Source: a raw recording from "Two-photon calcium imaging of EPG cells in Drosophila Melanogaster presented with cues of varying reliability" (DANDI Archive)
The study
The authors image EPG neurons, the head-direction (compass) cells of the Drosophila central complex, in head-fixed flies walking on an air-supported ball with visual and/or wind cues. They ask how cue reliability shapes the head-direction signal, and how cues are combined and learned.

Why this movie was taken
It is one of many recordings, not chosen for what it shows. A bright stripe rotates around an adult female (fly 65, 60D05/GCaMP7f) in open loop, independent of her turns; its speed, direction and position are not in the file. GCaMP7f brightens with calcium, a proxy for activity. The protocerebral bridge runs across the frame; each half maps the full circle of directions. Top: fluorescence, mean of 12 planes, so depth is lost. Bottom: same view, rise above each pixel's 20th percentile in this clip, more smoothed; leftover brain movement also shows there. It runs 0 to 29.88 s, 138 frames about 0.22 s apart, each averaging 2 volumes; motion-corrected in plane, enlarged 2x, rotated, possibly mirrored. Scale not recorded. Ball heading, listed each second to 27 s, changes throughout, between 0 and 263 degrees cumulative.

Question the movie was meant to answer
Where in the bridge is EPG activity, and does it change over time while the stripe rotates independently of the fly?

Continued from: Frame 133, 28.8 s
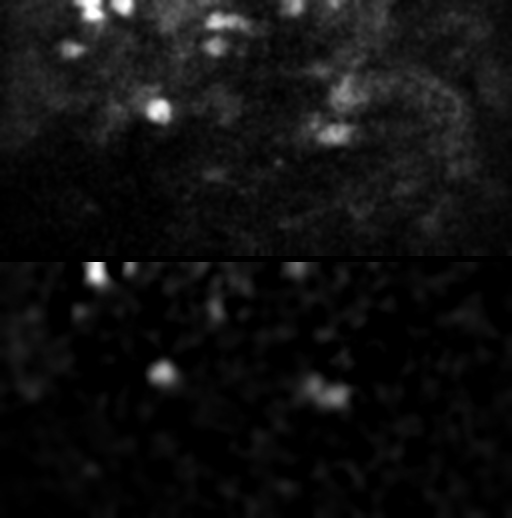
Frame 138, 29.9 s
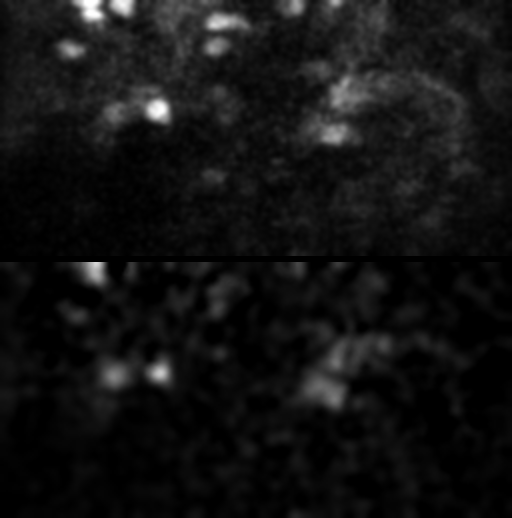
The compass bump is spreading back onto the arch after less than a second of leading at the midline end, the shortest of the five visits. Calcium rose on the arch at 29.2 s, strongest toward its medial end, and formed a continuous band with the midline site at 29.4 s that reached mid-arch; it then stayed weak to 29.9 s. The midline site is still active, so the handover is incomplete. With more of the signal near the active group than in the earlier returns, this outward return looks the most graded of the five, though it is also the faintest. That fits a back-and-forth push from turning or the stripe better than one-way circling.

The opposite strip reappeared at 29.2 s and by 29.9 s was compact at its end away from the midline, the expected partner of a medially placed arch bump. Its resting spot brightened to 29.4 s before easing, so slow calcium clearance alone no longer explains it.

Over the clip, EPG activity shifted repeatedly between two neighbouring regions about every six seconds, but without stripe position the driving cue stays unresolved.

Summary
EPG neurons encode heading as a calcium bump, which other work attributes to local excitation and broad inhibition. Turning and vision can move it, and each bridge half repeats the circle. The first frame shows a start-of-scan transient, not activity. By 1.7 s a paired bump had formed on the medial-to-middle arch of one half and in a strip of the other, and it held to about 4 s with a brief lateral lean near 3.3 s.

Activity then alternated between two neighbouring regions, with a period of about 5.9 s. The midline end of the arching half led at about 5.2–7.6, 11.1–12.6, 17.0–18.5, 22.9–24.6 and 28.6–29.2 s, with the arch active between visits. In the first four visits the active stretch crept further toward the midline before the arch relit. By 29.9 s the bump was spreading back onto the arch. The opposite strip faded when the midline site led and returned with the arch, so paired EPG populations were probably recruited together. Inward moves were mostly graded (clearest at 16.4 and 27.9 s); the returns at 12.9, 18.8 and 24.9 s looked abrupt. Probable cell bodies also rose and fell, lagging the terminals.

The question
The movie answers this partly. EPG activity lies mainly on the medial-to-middle arch with a paired strip in the opposite half (8.3 s), or at the midline end of the arching half (17.0, 23.1 s). It clearly changes over time, and 29.9 s shows a transition with both regions active. The large lateral signals at 0.0 s recur at the start of this fly's other recordings and are not activity.

The full path is not resolved: the midline site has no clear partner, probably because the far end of the opposite half is barely captured, and planes are averaged. The lateral arch and the inner part of the opposite half lit up only weakly here, although both can be seen active in other recordings of this fly. The bump therefore probably swung over a limited range, but a very fast pass around the rest of the circle would be missed. The movie does not show whether the bump follows the stripe or the fly's turns, because stripe position is missing.

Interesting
1. Midline visits began about every 5.9 s. This could reflect stripe rotation, at about 60 degrees per second if one visit equals one turn. In another fly under a rotating stripe (fly 30), the bump cycled about every 5.8 s and the ball about every 6.0 s; this fly's other two rotating-stripe recordings lack the rhythm, perhaps because the speed differed or the bump did not follow. Here, slow drift removed, ball heading rose and fell with bump position (correlation about 0.7), but fly 30's ball heading correlates with this bump as strongly in magnitude, with opposite sign. The link may therefore come from both flies turning with the stripe. Raw turning does not explain the bump: the ball turned about 159 degrees by 8 s while the bump left the arch and came back. Regularity: fairly sure; stripe as pacemaker: moderate. Test: align bump phase with stripe position and ball velocity, and repeat at other speeds and in darkness.

2. The swing was asymmetric: graded inward moves and slow inward creep, then mostly abrupt returns. The stripe may drag the bump until turning or a competing anchor pulls it back, or sampling may hide fast sweeps. In fly 30 the bump first swung back and forth for two cycles, then circled the whole bridge, so both modes occur. Confidence in the asymmetry is moderate; in its cause, low. Test: image the ellipsoid body faster, with stripe speed varied.

3. Three probable cell bodies followed the arch state, about 0.4 to 0.9 s behind the terminals, while one at the frame edge rose late in each of the first four midline visits, about 1.1 s behind that site. They probably belong to different heading groups, with slow somatic calcium. Confidence is moderate for both; a pair nearer the midline behaves like the frame-edge cell but more weakly. Test: cross-correlate somata and glomeruli in single planes, then trace the cells by photoactivation.

